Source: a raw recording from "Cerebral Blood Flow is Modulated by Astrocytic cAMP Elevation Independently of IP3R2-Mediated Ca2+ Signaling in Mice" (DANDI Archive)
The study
Astrocytes wrap the brain's blood vessels. The authors ask whether a rise in astrocyte cAMP changes vessel diameter, and whether this needs calcium release through the IP3 receptor type 2. They express bPAC, a bacterial enzyme that makes cAMP under blue light, in mouse cortical astrocytes by AAV.

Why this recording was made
It is one of several two-channel recordings following astrocyte cAMP and calcium together around bPAC stimulation; it was not chosen for what it shows. Male C57BL/6j mouse, 11 weeks, somatosensory cortex, region 1; awake or anaesthetised is not stated. Two-photon imaging of one field (the file metadata says one-photon; the caption is followed). Left: Pink Flamindo, brighter when cAMP rises. Right: GCaMP, brighter when calcium rises. Clip: stored frames 1-150 of 180, smoothed, fixed contrast per panel, no motion or bleaching correction. Grain and fine ripples are detector noise. The clock runs 0 to 149 s, but each 'second' is one frame; the real interval and scale are unknown. Both channels go dark at 40 to 42, probably detector shielding during the blue pulse, whose time is not stored.

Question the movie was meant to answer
Does either signal, cAMP or calcium, differ before and after the blue light, and if so where and when?

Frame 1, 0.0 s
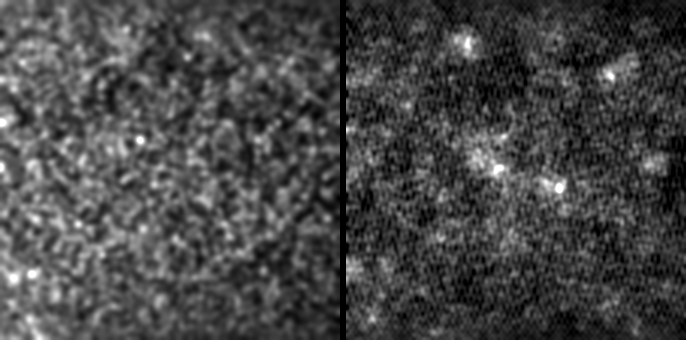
Cortical astrocytes fill this field: cell bodies that send out fine processes among the synapses and end in endfeet that wrap the vessels. Two messengers run inside them. Noradrenaline and other Gs-coupled signals normally raise cAMP, while Gq-coupled receptors make IP3, which releases calcium from the endoplasmic reticulum, largely through the IP3 receptor type 2. Here bPAC will bypass the receptors and make cAMP from ATP under blue light. If calcium follows, the two pathways are coupled, perhaps by PKA sensitising IP3 receptors; if cAMP rises alone, it can act without a calcium step.

The tissue is now in its pre-stimulus state. Pink Flamindo is low and nearly uniform, with no soma or endfoot standing out from the grain, so resting cAMP shows no resolvable pattern. Its few sharp puncta, mostly near one edge, have no clear GCaMP partners and are probably sensor aggregates or autofluorescence. GCaMP is patchier: several compact bright spots, including two neighbours at the centre, stand above a dim background of fine processes. They are probably somata or thick processes, but one frame cannot tell active calcium from strong expression. Dark gaps could be vessels, though no wall or endfoot sheath is clear.

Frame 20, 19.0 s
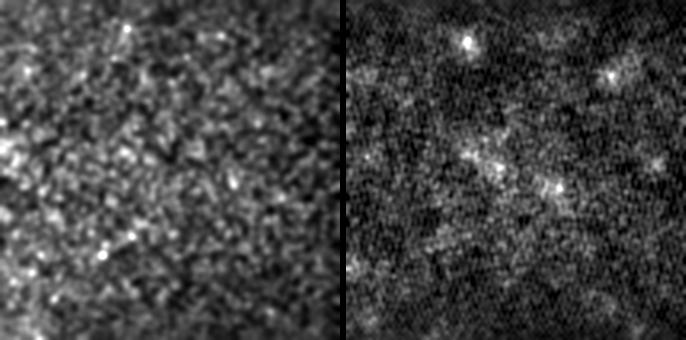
The astrocytes stay at rest before the light pulse, with no lasting change in either messenger. The GCaMP spots, including the central pair, hold their places and flicker without a sustained rise or a spreading wave. This steadiness favours somata or thick processes with plenty of sensor over cells caught mid-transient, although sustained high calcium would look the same. An extra GCaMP point near the centre at 6 s is not seen in the other frames examined, so it is too brief to separate from noise. Small calcium events in fine processes could still be hidden in the grain.

Pink Flamindo shows no cell-shaped rise, so any basal cAMP made by the astrocytes' own cyclases remains unresolved; the lattice at 3 and 13 s is electronic interference, not cAMP. Many of its sharp puncta flicker as noise does, but several keep returning to the same places, near the edge and also well inside the field. Those are probably fixed structures, such as sensor aggregates or autofluorescent bodies, and their steadiness says nothing about changing cAMP.

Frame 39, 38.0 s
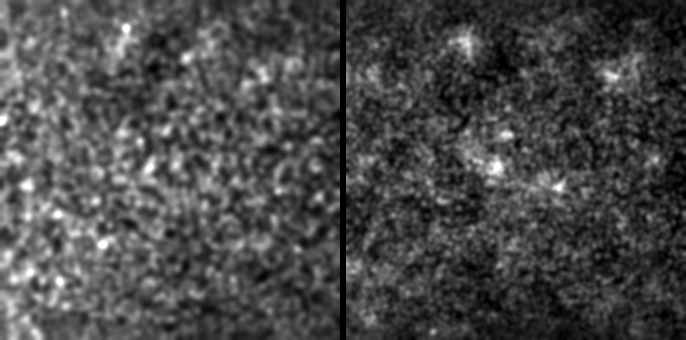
The astrocytes raise calcium briefly at many places together while no blue light has yet been given. GCaMP over the field climbs at 32 s, reaches about 1.3 times its earlier level at 33 s and is back by 36 s. The left central site is strongest, about one and a half times its usual brightness at 34 s, and a weak site near the left edge doubles at 33 s, while the uppermost site does not join. The tissue shifts sideways by about 1.5% of the field width at 31 s and has returned before the peak. A body movement with arousal could therefore have released noradrenaline, which in awake mice raises astrocyte calcium through alpha-1 receptors (PMC6981284, PMC7710743); whether this animal is awake is not stated, and a small shift in depth could add to the signal. A small point just above the central pair shows at 28 s and again at 38 s, which suggests a real fine process.

Pink Flamindo shows no astrocyte-shaped cAMP rise. One of its lasting points lies well inside the field, and another, with a short tail, roughly matches the uppermost GCaMP spot. That may be one astrocyte carrying both sensors, though bleed-through or autofluorescence is possible.

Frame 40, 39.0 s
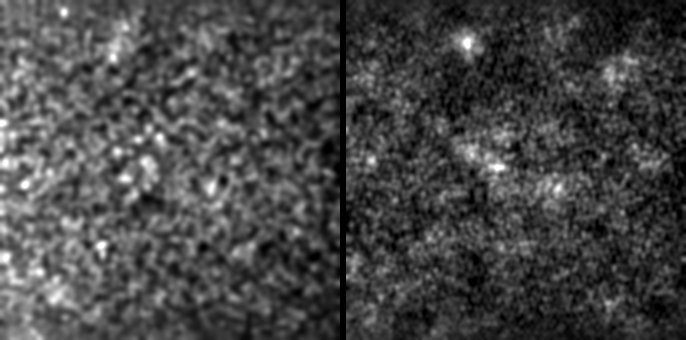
The astrocytes are at rest again in this last frame before both channels go dark, so the brief calcium rise at 32 to 35 s has left no lasting change. The uppermost GCaMP spot is sharper and brighter while the right-hand central spot is blurrier and the spot nearer the upper right is dimmer. These opposite, single-frame shifts argue against a shared calcium rise. The small point above the central pair has faded into a diffuse patch, so whether it is a real process remains unsettled.

Pink Flamindo is slightly brighter than before 37 s, but by a similar amount across the field, including the dim margin, so this is a drift in the background and not cAMP rising in cells. Several of its weak bright spots, not just the uppermost, fall roughly where GCaMP spots lie, including at both central spots. Probably some astrocytes carry both sensors, although bleed-through or autofluorescence could produce the same match. These sites are the best places to compare cAMP and calcium after the dark interval.

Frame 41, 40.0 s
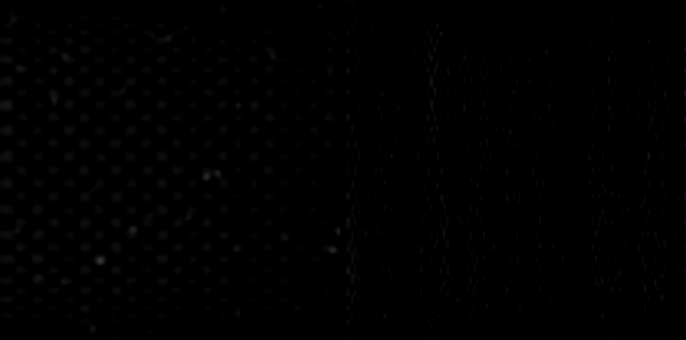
The astrocytes cannot be read at this moment. Pink Flamindo and GCaMP disappear together across the whole field, background included, which no fall in cAMP or calcium would do in one frame, so the detectors were probably shielded. The regular dot lattice and the few isolated points left in the Pink Flamindo panel, like the streaks in the GCaMP panel, have no cell shape and match no earlier astrocyte site; they are electronic pattern and noise.

If the blue pulse falls here, bPAC is probably now absorbing light and turning ATP into cAMP inside the astrocytes, but nothing in this frame shows it. In other work, bPAC stays active for seconds to tens of seconds after light ends, so a cAMP rise should outlast a short gap and still be visible in Pink Flamindo afterwards. A brief calcium transient confined to the gap would be missed, so only a lasting or delayed GCaMP change can be tested.

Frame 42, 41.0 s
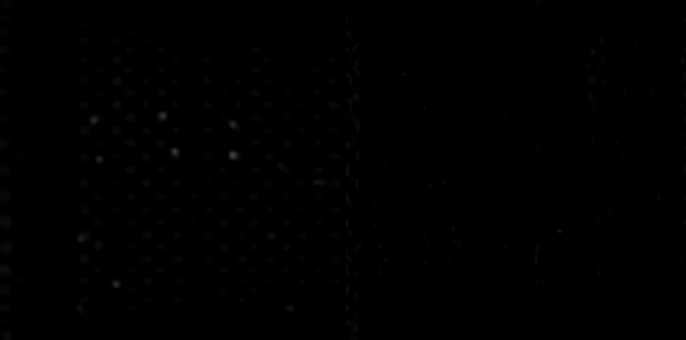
The astrocytes remain unreadable, because both channels are still dark and neither sensor reports on them. The isolated bright points in the Pink Flamindo panel have all changed position since the last frame, and the lattice has partly faded near one edge. A cell body or process would stay put, so these are stray detector counts and electronic pattern, not cAMP appearing in cells. The single GCaMP point is equally isolated and gives no evidence of a calcium event.

If blue light is on now, cAMP is probably building up wherever astrocytes express bPAC, set by the balance between its synthesis and breakdown by phosphodiesterases. PKA could then begin to act, but none of this is visible. The real frame interval is unknown, so the length of the unseen period is too. The first lit frames will therefore show whatever cAMP has already accumulated, not necessarily the start of its rise.

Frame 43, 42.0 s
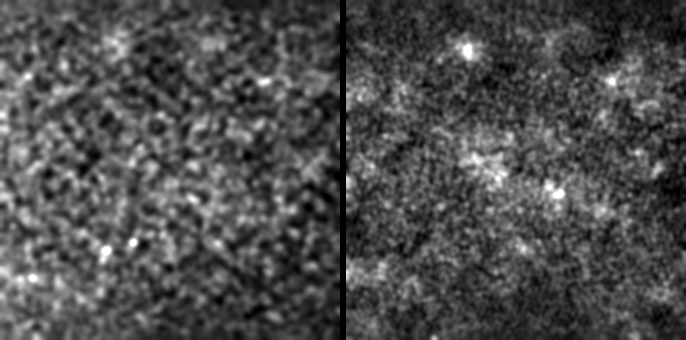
The astrocytes can be read again, and calcium is already somewhat raised. GCaMP over the field is about 1.3 times its resting level and all parts of the field share in it, while the familiar spots themselves, at the uppermost, upper-right and central sites, have hardly changed. The added signal therefore lies mostly between them, where fine processes run. It is spread too evenly to be a travelling wave. The tissue also lies about 1.5% of the field width from where it was before the dark interval, as it did at 31 s just before the earlier calcium rise, so the animal may have moved or been aroused, and part of the change may come from a different depth.

Pink Flamindo returns as grain at about its earlier level, without a distinct soma or endfoot. The jump from darkness is the detectors recovering, so it says nothing about cAMP. One of its sharp lower points is the fixed one seen throughout the rest period, carried along by the shift; its neighbour has no GCaMP partner and is probably noise.

If bPAC was activated, cAMP may still be accumulating, so only a lasting increase would show it.

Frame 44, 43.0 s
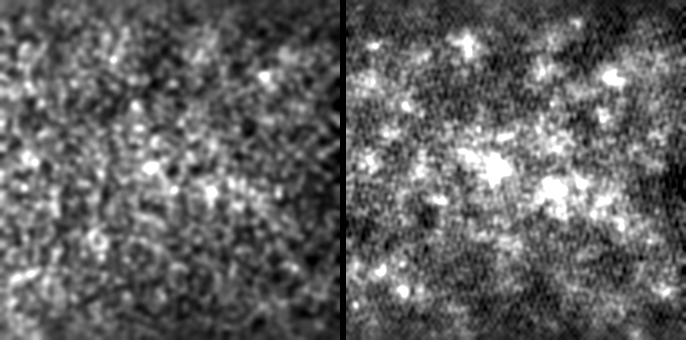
The astrocytes now show strongly raised calcium at many sites at once, far above the rise at 32 to 35 s. GCaMP over the field is about twice its resting level. It brightens and broadens at both central sites, the strongest, and at the uppermost and upper-right sites, while new spots appear between them and toward the lower left. The sites rise unequally, from about 1.4 to 2.5 times, so a simple change in detector gain is a poor explanation. With no travelling front between these two frames, calcium is probably being released in many cells or processes nearly together.

Pink Flamindo also brightens, most in the central area and at both central sites, where GCaMP rises most. It rises in nearly the same proportion to GCaMP as it did at 32 to 35 s, before any light, so most of it is probably GCaMP signal leaking into this channel. A small cAMP rise could lie beneath it.

If bPAC was activated, cAMP and PKA may be sensitising IP3 receptors to resting IP3; both effects are known for the type 2 receptor (PMC5471599). Noradrenaline released by arousal or movement could also raise calcium, so timing alone does not prove that cAMP caused it.

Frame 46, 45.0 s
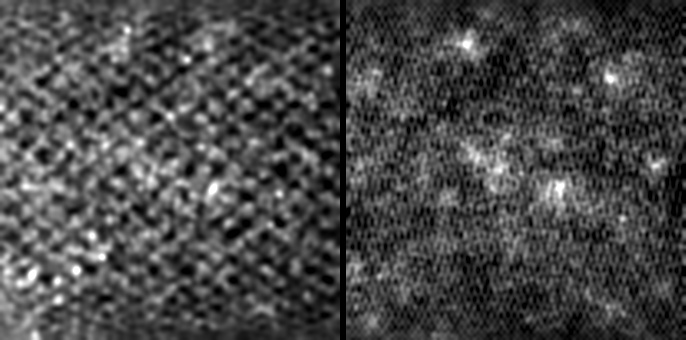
The astrocytes' calcium rise is brief. GCaMP over the field falls from about twice its resting level to 1.7 times at 44 s and about 1.1 times at 45 s. The diffuse signal between sites falls first, while both central sites stay bright at 44 s; at 45 s the right-hand central site is still somewhat raised, and the left central, uppermost and upper-right sites are near their earlier brightness. In other work, pumping calcium back into the endoplasmic reticulum and out of the cell ends such transients. However, bPAC-made cAMP should outlast this, so a lasting PKA effect on IP3 receptors now looks less likely; a short burst of calcium release or arousal-driven noradrenaline remains possible. Because nearly the whole field rose and fell together, a shift in focus is another alternative.

Pink Flamindo falls along with GCaMP, as expected if most of its rise was bleed-through. One point at the right-hand central site stays bright at 44 s, but a weak point lay in the same place before the dark interval, so it is probably a fixed structure or one cell carrying both sensors. The lattice at 45 s obscures any small change.

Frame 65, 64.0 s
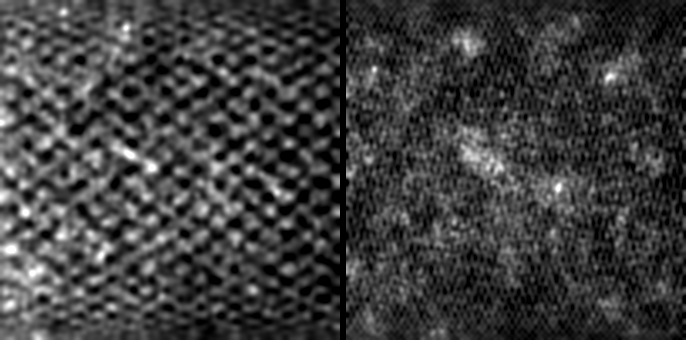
The astrocytes have settled after the brief calcium rise, and no second or delayed rise follows. GCaMP keeps reporting the uppermost, upper-right and central sites, which flicker independently: the left central site is a compact point at 58 and 61 s, then a diffuse elongated patch at 64 s. Sustained cAMP-driven release through IP3 receptors should have raised these sites for longer, so that idea is weakened further.

Pink Flamindo shows no distinct soma, endfoot or process. Averaged over the area where calcium had risen, however, it stays slightly above its earlier level until about 54 s, after GCaMP there has returned to rest, and is level with it by 54 to 62 s. Calcium bleed-through should have ended with the calcium, so this could be a small cAMP rise being cleared by phosphodiesterases, but it is at the limit of the noise. The point at the right-hand central site recurs until 58 s, as it did before the dark interval, so it is probably a lasting structure. At 64 s, a short streak lies along the left central GCaMP patch, but it follows the lattice's slant and appears only once. The Pink Flamindo feature near the uppermost GCaMP spot is elongated, with two points flanking that spot.

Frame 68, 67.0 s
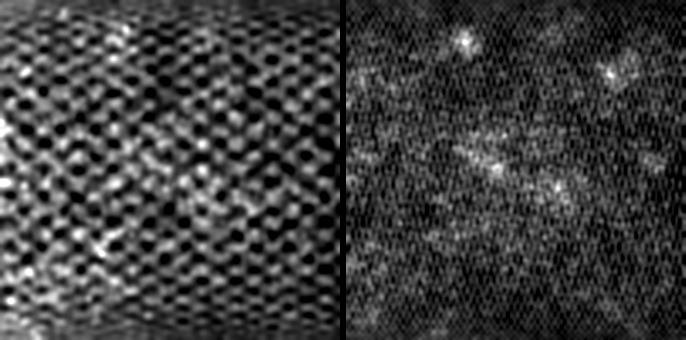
The astrocytes stay near their resting state, with no new rise in either messenger after the brief calcium event. GCaMP at the uppermost site is brighter from 65 s on than at 64 s, but the left central patch becomes fainter except for a compact point at its lower end, and the upper-right site barely changes. These small, independent shifts fit local calcium fluctuations or noise, not a shared late response. The small point above the central pair returns at 66 s and is faint at 67 s, which again favours a real fine process.

Pink Flamindo still shows no astrocyte-shaped cAMP rise, although the strong lattice would hide a modest one. The streak along the left central site breaks into separate points at 65 s and is then lost, so it was probably electronic pattern. A lower-left point stays in place while the lattice around it changes, so it is probably a real structure; without a clear GCaMP partner, it could be a sensor aggregate or autofluorescence.

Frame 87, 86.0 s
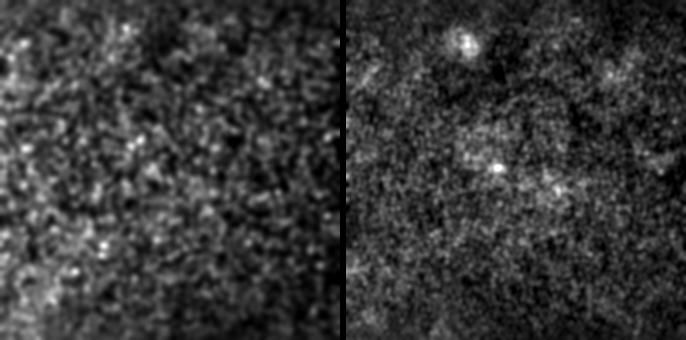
The astrocytes remain near rest, and neither a delayed calcium rise nor a late cAMP rise appears. GCaMP keeps reporting the same sites, each changing on its own. The left central site is two-part at 76 s and a single sharp point in a diffuse patch at 86 s, while the right-hand central site peaks at 80 s and the upper-right site is weak by 83 s. This fits local calcium fluctuations or noise, rather than release driven across the network by lasting cAMP.

The lattice is largely absent from 70 s, so Pink Flamindo gives a cleaner test, yet no soma, endfoot or process brightens. Its background instead fades slowly, by a similar amount in bright and dim parts of the field, while its fixed points keep their contrast. That is a drift of the background, not cAMP falling inside cells. bPAC-made cAMP may have been too small to detect or already cleared by phosphodiesterases. The lower-left point returns at 70, 76, 83 and 86 s but is unclear at 73 and 80 s, so it is probably a dim real structure near the noise limit. A point near the right-hand central site shows at 70 s but is not steady, so it gives no evidence of sustained cAMP.

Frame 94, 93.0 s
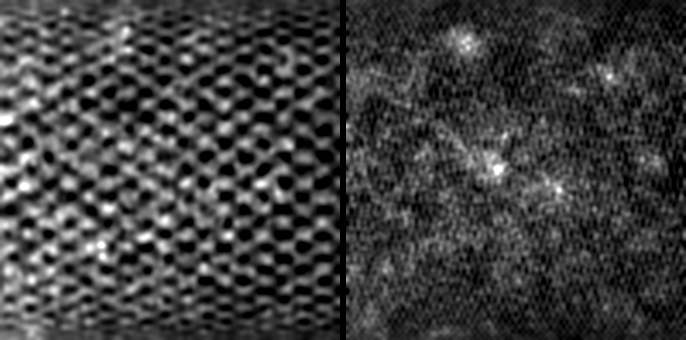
The astrocytes stay near rest, with no late rise in either messenger. GCaMP at the left central site dims into separate weak points at 91 s, then becomes brighter and compact by 93 s, while the right-hand central, uppermost and upper-right sites show no matching increase. That fits a small local calcium fluctuation or noise, not renewed release across the network. At 93 s a thin line runs from this site up and to the left, as a calcium-filled process would, but it is clear in only this frame and fine ripple is present, so I would not call it a calcium event. The small point above the pair is back at 92 and 93 s, again favouring a real process, and a weak site near the right edge also recurs.

Pink Flamindo cannot test for a modest cAMP rise once the lattice returns from 88 s. The lower-left point and the point near the uppermost GCaMP site recur through it in most frames, so both are probably real structures, but neither brightens lastingly as accumulating cAMP would require.

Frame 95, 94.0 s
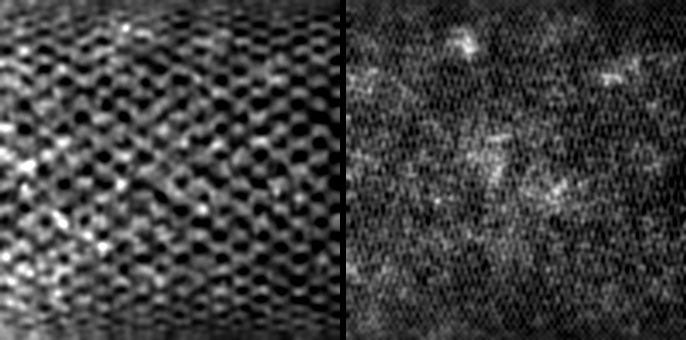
The astrocytes stay near rest, and the small calcium increase at the left central site does not last. GCaMP there loses its compact bright point and returns to a diffuse patch, while the uppermost and upper-right sites look slightly brighter or broader. Such opposite changes within one frame fit local fluctuations or noise, not a shared release of calcium. The thin line that ran up and to the left from the left central site is no longer distinct, which weakens the idea of a calcium-filled process. The small point above the central pair persists as a short bar, so a real fine process remains likely there.

Pink Flamindo still shows no astrocyte-shaped cAMP rise, though the lattice could hide a modest one. The lower-left point and the one near the uppermost GCaMP site stay in place as the lattice shifts, supporting real structures. A new short streak near the lower-left point has no clear GCaMP partner and is probably lattice or noise.

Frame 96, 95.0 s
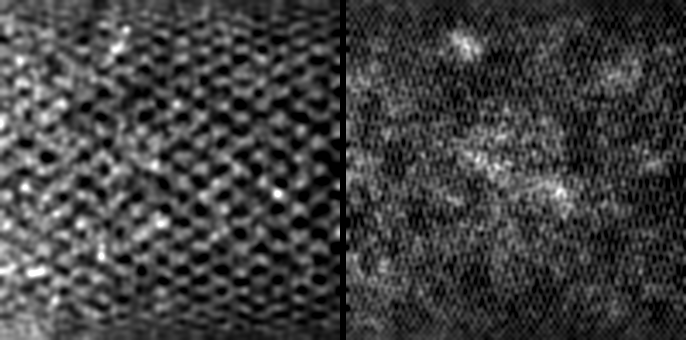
The astrocytes stay near rest, with no shared rise in either messenger. GCaMP at the left central site spreads into a slanting band reaching toward the right-hand central site, which is slightly brighter. A process between the two could look like this, but so could grain in one frame. Meanwhile the upper-right site dims and blurs and the uppermost barely changes, so calcium is probably fluctuating locally, if at all. The small bar above the central pair fades into diffuse signal again.

Pink Flamindo still shows no astrocyte-shaped cAMP rise under the lattice. The lower-left point stays roughly in place, while the streak near it at 94 s is gone, as expected for noise. The point near the uppermost GCaMP site gains a short tail that falls on that site, as one did around 38 s. This again fits one cell carrying both sensors, but bleed-through remains possible. A sharp point to the right of centre has no GCaMP partner; weaker signal returns there in earlier frames, so it may be a fixed body rather than noise.

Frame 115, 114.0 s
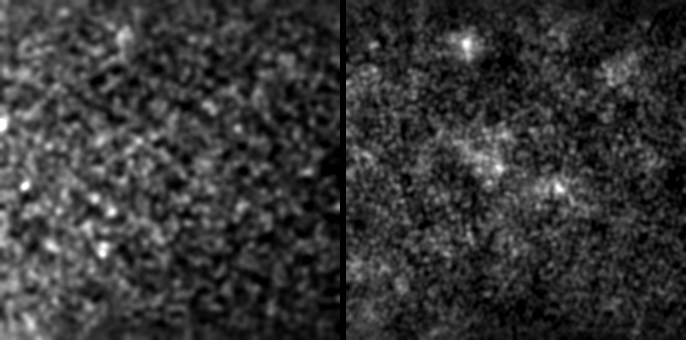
The astrocytes remain near rest, with no lasting or delayed rise in either messenger. The lattice has largely cleared from Pink Flamindo by 98 s, yet no soma, endfoot or process field brightens, so the test for late cAMP is again negative for anything but a small, diffuse rise. The lower-left point recurs throughout, split or blurred at times, and a second point nearer the left edge recurs in most frames. Both are probably real but not accumulating cAMP. A bent thread from the lower-left point at 108 s does not last.

GCaMP at the left central site is diffuse at 104 s and compact at its lower end from 108 s, while the upper-right site sharpens at 108 s and then blurs, which fits independent fluctuations or noise. The band linking the central sites is gone, so a connecting process is less likely.

The Pink Flamindo feature near the uppermost GCaMP site is still elongated, with two points flanking that site, so a shared cell or bleed-through remains possible.

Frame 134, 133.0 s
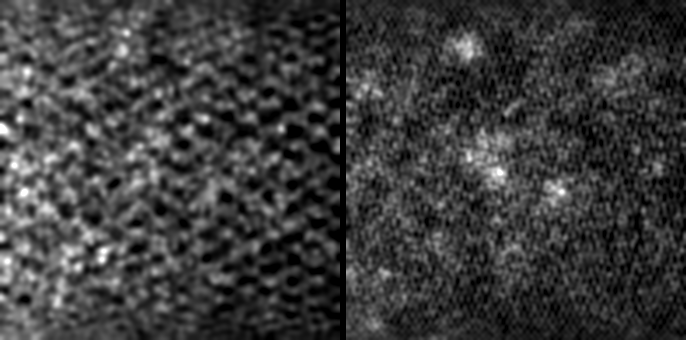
The astrocytes stay near rest, with no late rise in cAMP and only a small change in calcium signal at the end. Pink Flamindo gives its cleanest test at 120 s, when the lattice is almost gone, and no soma, endfoot or process field stands out. From 124 to 130 s the lattice would hide a modest cAMP rise. At 133 s the region around the lower-left point looks somewhat brighter, but it has no cell outline and the lattice is still fading, so it is not evidence of new cAMP. The lower-left point itself is bright at 120 and 124 s, lost in the lattice at 127 and 130 s, then back as a split point, like a dim fixed structure.

GCaMP at the right-hand central site peaks at 120 s, fades by 124 s and partly returns, while the left central site is sharpest at 124 s and the upper-right site at 127 s. These staggered changes fit local calcium fluctuations or noise, not a shared drive from cAMP. At 133 s the tissue shifts by about 1% of the field width and GCaMP over the field is about 15% brighter, so movement can come with a slight rise, whether from a change of depth or from calcium itself. A short bar above the central pair may be the recurring fine process.

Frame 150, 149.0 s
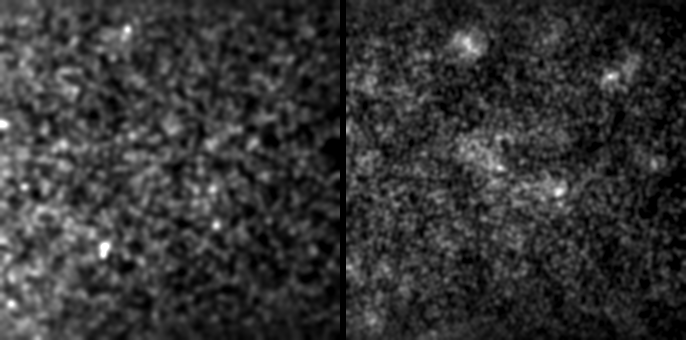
The astrocytes show another brief calcium rise at many sites, and it is gone within a few frames. GCaMP over the field climbs at 139 s, reaches about one and a half times its level at 140 and 141 s and has mostly fallen by 142 s. The right-hand central site brightens strongly, the upper right joins at 141 s, and a weak site near the left edge doubles at 140 s; the uppermost site joins little. By 144 s the field is at rest again, and it stays so at 149 s.

No dark interval comes just before this one, nor before the rise at 32 to 35 s, so such rises need neither blue light nor detector recovery. Spontaneous calcium release or arousal-driven noradrenaline could expland them, and a small tissue shift at 139 s leaves movement in depth possible. The rise at 43 s was larger than either, so a contribution from the light is not excluded.

Pink Flamindo rises faintly with this event, in the same proportion to GCaMP as at 43 s, which again points to bleed-through. No cell-wide cAMP rise follows, including at 149 s, when the lattice is faint. Both signals end somewhat dimmer than they began, but this loss is gradual, without a step at the dark interval, so it probably reflects bleaching or slow drift, not a lasting change in either messenger.

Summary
Astrocytes run cAMP and calcium as two linked messengers. Here bPAC should make cAMP directly under blue light, and any calcium rise would show coupling, perhaps through PKA acting on IP3 receptors.

From 0 to 31 s the cells rested: GCaMP marked stable sites (uppermost, upper right, a central pair) that flickered separately, while Pink Flamindo showed only fixed points and grain. Calcium rose briefly to about 1.3 times rest at 32–35 s, before any light. At 40–41 s the detectors were dark, probably around the pulse. GCaMP was already about 1.3 times rest at 42 s, doubled at 43 s and was near rest by 45–47 s. A smaller rise followed at 139–141 s, about 1.5 times.

Pink Flamindo rose with GCaMP at 43 s in the same places and in the same proportion as in the two rises away from the light, so most of that is probably bleed-through. A faint excess lasted until about 54 s. No distinct cell body or endfoot stood out.

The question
Calcium: yes, briefly. GCaMP rises across the field, most at the central sites, at 42–44 s, and does not differ lastingly. Four companion recordings, all with bPAC, also show a rise of 1.5 to 2.4 times in the first frames after darkness, so it is tied to the light or its shielding and not chance. Similar but smaller rises occur without light, so cAMP is not shown to be the cause.

cAMP: only a weak hint. Where calcium had risen, Pink Flamindo stays slightly raised at 46–54 s, after GCaMP has recovered. The companions show a clearer tail of the same kind. Bleed-through is poorly fitted by a tail, but interference, light effects on the sensor and a slow even fading of the background limit the reading. No recording without bPAC was available.

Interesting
1. Calcium rose at many sites together at 32–35, 42–44 and 139–141 s, and the tissue shifted at 31, 42 and, slightly, 139 s. Movement or arousal, acting through noradrenaline, could synchronise astrocytes. Confidence is low to moderate, because a change of depth could mimic this and a shift at 133 s brought only a 15% rise. Test by recording pupil, locomotion and a calcium-insensitive marker, then blocking alpha-1 receptors.

2. Between these events the sites fluctuated separately: the left central patch was compact at 0 s, elongated at 64 s and without its compact point at 94 s. Calcium may be regulated locally within each process, as known from other work. Confidence is low because of the noise. Test with faster, motion-corrected imaging in IP3R2-knockout mice.

3. The Pink Flamindo tail after 45 s outlasts calcium, as bPAC-made cAMP should: in neurons, bPAC-driven cAMP currents took about 10 s to halve after a flash (PMC8522238). Confidence is low in this recording, moderate with the companions. Test with a cAMP-insensitive sensor mutant, blue light without bPAC, and GCaMP alone to measure bleed-through.

